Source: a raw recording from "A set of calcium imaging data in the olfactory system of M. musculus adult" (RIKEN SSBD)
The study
In vivo two-photon GCaMP imaging of sensory neurons, their axon terminals in olfactory bulb glomeruli, and mitral/tufted cells. The collection compares activity during nasal airflow (natural breathing, artificial sniffing or continuous flow) and during odors at several dilutions.

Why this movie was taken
It is one of many odor trials, not chosen for what it shows. A living, tracheotomized adult mouse under artificial sniffing (one cycle per 0.6 s, inferred) receives butyric acid 1:100 (inferred from the label) for 12 s. Onset near 55 s is only inferred from sampled trials of the series, so odor would end near 67 s. GCaMP3 reports calcium in mitral/tufted cells (dendrites in glomeruli, inferred). Both panels show the same 199 x 24 µm strip, 0.66 µm per pixel. Top: gray fluorescence, fixed contrast, lightly smoothed. Bottom: dF/F against the 48-53 s mean, 4 µm blur: black no change, red +30%, yellow +80%, white +150% or more, blue -25%, cyan -50%. The 270 frames, each the mean of 3 scans, are 0.104 s apart, covering 48.0-75.9 s of 81 s. Detector offset is not subtracted; motion and bleaching are uncorrected. No breathing trace is available.

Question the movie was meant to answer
Does fluorescence change around the odor period, where in the strip, in which direction, and with what timing relative to odor and sniff cycles?

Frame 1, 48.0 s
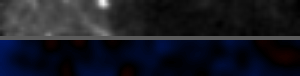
Mitral and tufted cells are the olfactory bulb's output neurons. Each usually sends one apical dendrite into a single glomerulus, where its tuft receives glutamate from sensory axons that all express the same odorant receptor. Periglomerular and other local interneurons shape that input with inhibition, so an odor can excite one glomerulus's output cells and suppress another's. Airflow alone can also drive sensory neurons, partly through their mechanosensitivity, so sniffing can pace these cells without odor. GCaMP3 follows their calcium, a slow and smoothed proxy for depolarization and spiking. The trial asks what butyric acid adds to, or removes from, this sniff-driven background.

The labelled neuropil fills about 70 µm at one end of the strip, a plausible span for a glomerular tuft. An oblique process, probably a dendrite, runs along its border, and a very bright body about 7 µm across, cut by the strip edge, could be a small soma or a thick dendrite in cross-section. The rest is weakly labelled. Fractional changes there are noisy from spot to spot, and because the detector offset is not subtracted they understate the true change more than in the neuropil.

The cells are in their pre-odor state: calcium lies close to the baseline mean, slightly below it across much of the neuropil. That might be a sniff-cycle trough, but one frame cannot separate it from noise.

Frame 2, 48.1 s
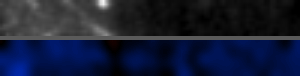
The output cells are still in their pre-odor state, and calcium falls together in the glomerular tufts and beyond them. Fluorescence sinks to about 9% below baseline in the neuropil and about 5% below in the weakly labelled tissue within 0.1 s. A local circuit event, such as periglomerular inhibition of one tuft, should stay largely within its glomerulus, so selective inhibition is unlikely. A sniff-cycle trough is a better candidate: airflow reaches much of the olfactory epithelium at once, so its pause could quiet several glomeruli together.

The bright body and the dendrite-like process keep their places to within about 0.1 µm, so sideways tissue movement does not explain the drop; a small focus change could still contribute. To be credible, a shared trough must recur about every 0.6 s, or six frames.

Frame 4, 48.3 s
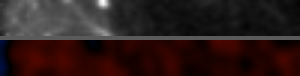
The output cells are still in their pre-odor state, and the dip at 48.1 s has reversed: calcium partly recovers by 48.2 s, then rises to about 7% above baseline in the neuropil and 4% in the weakly labelled tissue by 48.3 s. An increase this fast is possible for GCaMP3 if many cells depolarize together, and a climb lasting about 0.2 s would fit within a 0.6 s sniff cycle. A shared sniff-driven rise is therefore more plausible than before, but one swing does not establish a rhythm.

The rise reaches beyond the glomerulus, which does not rule calcium out. A single tuft's input should brighten mainly its own glomerulus, but airflow can drive many glomeruli at once, and out-of-focus active neuropil could add to the weakly labelled tissue. A focus change shared by the whole strip would look similar. The tissue keeps its sideways position, so lateral movement is a poor explanation.

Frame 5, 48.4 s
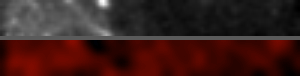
The output cells are still in their pre-odor state, and the rise that began after the 48.1 s trough continues. The glomerular neuropil is now about 12% above baseline, up from about 7%, and its outer end has climbed from slightly below baseline to about 7% above. The tissue stays in place between these frames, so the outer end has brightened rather than moved back, which makes a real calcium rise in the tufts more plausible. A climb over about 0.3 s fits half a sniff cycle, as if airflow-driven sensory input were depolarizing these cells together.

The weakly labelled tissue also brightens, patchily, to about 8-9%, while spots beside the bright body and just beyond the neuropil border stay near baseline. Other airflow-driven processes or out-of-focus active neuropil could supply that diffuse part, but a focus change could also lift everything. Sniff pacing predicts a fall soon, with another trough near 48.7 s.

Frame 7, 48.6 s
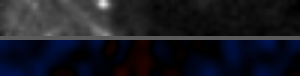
The output cells are still in their pre-odor state, and the fall predicted from sniff pacing has begun. The glomerular neuropil drops from about 12% above baseline to about 4% above at 48.5 s, then slightly below it by 48.6 s. This timing fits sensory drive to the tufts easing late in a 0.6 s sniff cycle, but the cycle is not yet complete.

The fall is as fast as the rise, which does not by itself argue against calcium: a slow indicator smooths a small, repeated input into a nearly symmetric ripple. Much of the weakly labelled tissue falls too, as a shared airflow drive would predict. The bright body also moves about 0.5 µm further into the strip and looks slightly dimmer, so a small movement or focus contribution remains possible. A band just beyond the neuropil border stays slightly above baseline.

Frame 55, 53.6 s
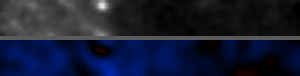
The output cells are still in their pre-odor state, and a 0.6 s rhythm is now established. Since 48.6 s the glomerular calcium has risen and fallen on eight successive cycles, from about 5-10% below baseline to 5-12% above; the latest climbs from 10% below at 53.0 s to 9% above at 53.2 s and is back at 8% below by 53.5 s. That period matches the sniff, as expected if airflow repeatedly drives the sensory axons feeding these tufts. The weakly labelled tissue swings in step, with roughly half the fractional amplitude, although the unsubtracted offset shrinks its fraction most.

Movement is too small to be an obvious cause: the bright body follows the rhythm by only about 0.1 µm. The 1.3 µm slide into the strip at 53.6 s is a single event, and it creates the false gain beside the body. A rhythmic focus change is harder to exclude.

The weakly labelled tissue's peaks have slipped from about 10% at 49.0 s to 3% at 53.2 s, and the band just beyond the border now stays at or below baseline. Slow drift probably explains this better than inhibition. No odor response is evident.

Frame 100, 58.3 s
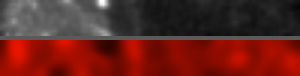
The output cells have switched from weak sniff-paced ripples to strong excitation, probably by butyric acid. The glomerular neuropil leaves its pre-odor range at 55.3 s, reaches about 60% above baseline by 55.6 s and peaks highest, near 65%, on the second pulse at 56.1 s. Odor-driven sensory axons probably excite the tufts strongly on each sniff, and GCaMP3 does not fully decay before the next one, so calcium now stays raised even between sniffs. In the latest cycle it peaks near 56% (70% in parts) at 58.0 s and falls only to about 20%.

The weakly labelled tissue joins later and recruits more slowly. It begins to rise near 55.5 s and builds over four pulses to about 38% at 57.4 s. Each of its peaks trails the neuropil by about 0.1 s; the latest, about 32%, comes at 58.1 s, when the band about 18 µm beyond the border is also brightest. Out-of-focus light from the same tuft should peak with it, so later-driven cells, perhaps in another glomerulus, may contribute.

A low patch sits on the bright body, which has moved only about 0.2 µm from its baseline place. The body probably adds bright label with little odor-driven change, diluting the fractional rise there, rather than marking inhibition.

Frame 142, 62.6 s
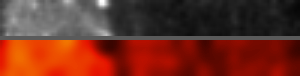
The output cells are still responding to butyric acid about 7 s after the inferred onset, so excitation is sustained and still paced by the sniff. Across the latest cycle the glomerular neuropil peaks near 47% above baseline at 62.1 s, falls to about 15% at 62.4 s and is back near 40% and climbing by 62.6 s. Since 58 s the peaks have slid from just under 60% to about 47% and the troughs from about 20% to 15%. That gradual decline could reflect receptor adaptation or growing inhibition by interneurons; adaptation of the glutamate input over successive inhalations is common in other glomeruli [PMC8059884]. Slow drift could do the same.

The weakly labelled tissue again lags, reaching about 28-30% at 62.2-62.3 s and staying above the neuropil as the neuropil falls. It has trailed by about 0.13 s through this whole stretch, which strengthens the case for later-driven processes there. Sniff-locked sideways movement stays below about 0.2 µm, too little to explain a delay in such featureless tissue, though focus changes are harder to exclude. The low patch on the bright body persists all cycle, as expected if that bright label hardly changes with odor.

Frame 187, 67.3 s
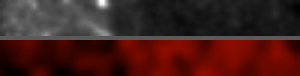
The output cells are still excited on each sniff about 12 s after the inferred onset, but their whole response has continued to decline. Since 62.7 s the glomerular neuropil's peaks have fallen from about 50% above baseline to 40-42%, and its troughs from 14% to 8%, so calcium is no longer clearly raised between sniffs. In the latest cycle it rises from about 8% at 66.7 s to 40% by 66.9-67.0 s and sinks to about 6% by 67.3 s. Peaks and troughs sink together, which fits slow adaptation of the sensory drive better than pulses that are merely cut short; growing inhibition, bleaching or focus drift could also lower both.

This fall cannot be read as odor offset, because the trough before 67 s was almost as low. The next few peaks will be the test.

The weakly labelled tissue again peaks later, at about 26% near 67.1 s, and remains brighter than the neuropil at 67.3 s. Its peaks have declined only slightly, from about 30%, so the two regions differ in adaptation as well as timing. Later-driven processes would explain both.

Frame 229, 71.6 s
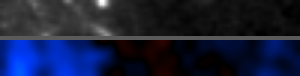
The output cells in this glomerulus have left the odor-excited state and are now quieter than before odor. Their last pulse was at 67.0 s; on the next sniff the neuropil kept falling, crossing baseline near 67.4-67.5 s, reaching 15% below by 67.9 s and settling about 19% below (roughly 12-27% across the tuft). The decay has a time constant of about 0.3 s, so it may largely reflect calcium and GCaMP3 clearing once drive stops. The sniff-locked swing has shrunk from about 9% on either side of the mean before odor to less than 1%.

The tissue beyond the border behaves differently. It still pulses at 67.6 s (about 23% above baseline), then at 68.2, 68.8 and 69.5 s with shrinking peaks (15, 9 and 7%), and afterward keeps a small rhythm around baseline, including a rise near 71.2 s. Sniffing therefore probably continues, and the silence is selective for this glomerulus. Other cells may respond to lower residual odor.

The baseline included sniff-driven calcium, so losing that drive would lower it. Adapted sensory neurons, lingering interneuron inhibition or reduced intrinsic excitability could each be responsible. Bleaching is too slow for this drop, and the fine processes stay crisp, so defocus is unlikely.

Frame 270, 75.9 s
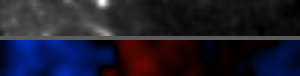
The output cells in this glomerulus are regaining their sniff-driven excitation while still in the post-odor low, about 9 s after the inferred offset. From about 72.4 s small pulses return every 0.6 s and grow: their peaks climb from 18% below baseline near 71.8 s to about 11% below at 75.4 s. The troughs hardly move, from about 20% to 18% below. Airflow is probably driving these tufts again, though the swing is less than a third of its pre-odor size.

Recovery therefore appears first in the sniff-evoked rise rather than in the floor. Sensory neurons coming out of adaptation would produce this, as would fading interneuron inhibition or recovering excitability. A slow focus change should lift peaks and troughs alike, so it fits less well.

Tissue just beyond the border follows the same rhythm, from about 8% above baseline to 5% below and back, with no measurable lag behind the neuropil. The 0.1 s delay may therefore have belonged to the odor response. Such synchrony also fits shared focus movement, but the neuropil's swing grew while that of the tissue beyond stayed about the same, which one shared movement would not readily produce.

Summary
Mitral and tufted cells receive odor-driven glutamate from sensory axons in glomeruli, while local interneurons limit their output. Before odor (48.0-55 s), calcium in the glomerular tufts rose and fell weakly, by about 9% around its mean, with each 0.6 s sniff; a small focus contribution cannot be excluded.

At about 55.3 s these cells entered a strongly excited state, reaching 60% above baseline within 0.3 s. Sensory input probably arrived on every sniff and outlasted GCaMP3 decay, so neuropil calcium peaked near 65% at 56.1 s and stayed 20-25% above baseline between sniffs. Peaks and troughs then sank together, to about 42% and 8% by 67 s, as expected if the drive slowly adapts.

The last neuropil pulse came at 67.0 s, about 12 s after the first. Neuropil fell below baseline by 67.5 s and settled near 19% below, almost without sniff rhythm, while the tissue beyond still pulsed. From about 72.4 s small sniff-locked pulses returned, with peaks recovering to 11% below by 75.4 s.

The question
Largely answered. Fluorescence increases around the odor period, from 55.3 to 67.3 s in the neuropil, and pulses every 0.6 s. The weakly labelled tissue starts about 0.2 s later, builds over four pulses to 38%, peaks about 0.13 s after the neuropil on each sniff, and pulses on until about 69.5 s. Its rise looks smaller as plotted, but the unsubtracted detector offset dilutes weakly labelled tissue most, so which region changes more in true fraction is not settled. After odor only the neuropil falls clearly below baseline.

Three other butyric acid trials of the same field show the same onset within about 0.5 s, lag, end and undershoot (18-21%). The size of sideways movement varies several-fold between trials while the pre-odor swing does not, so such movement is not the main source. Sniff phase and response latency remain unknown, because breathing was not recorded and odor onset is inferred from the signal itself. All four trials use the same odor, so specificity, including a response to valve switching alone, is untested.

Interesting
1. The tufts stay below their pre-odor calcium level for at least 8 s after odor and lose their sniff rhythm while neighbouring tissue keeps one; the rhythm then returns before the floor rises. The pre-odor level is restored by the next trial, which argues against bleaching. Adapted sensory neurons, interneuron inhibition or reduced excitability could remove the airflow-driven component. Peripheral adaptation is a reasonable favourite: 30 s of odor depresses later glomerular responses for minutes, mainly through the sensory neurons [PMC4585128]. I am confident in the drop, not its cause. Axon-terminal imaging, GABA receptor block and blank-air trials could separate these.

2. During odor the neuropil's peaks and troughs decline together, while the weakly labelled tissue's peaks decline less. The output cells of different glomeruli may adapt differently, as glutamate input does elsewhere [PMC8059884]. Confidence is high for the pattern in the neuropil, low for the mechanism. Recorded sniffing, several concentrations and continuous airflow could test it.

3. The weakly labelled tissue lags the neuropil during odor (0.11-0.13 s in all four trials) but not before odor, and not at 72-76 s. Airflow may drive both together, while the odor recruits them at different sniff phases; another glomerulus's processes are a likely source. Confidence is moderate to high that the lag is neural, low for its source. Faster imaging at several depths, with varied sniff rates and odors, would test it.

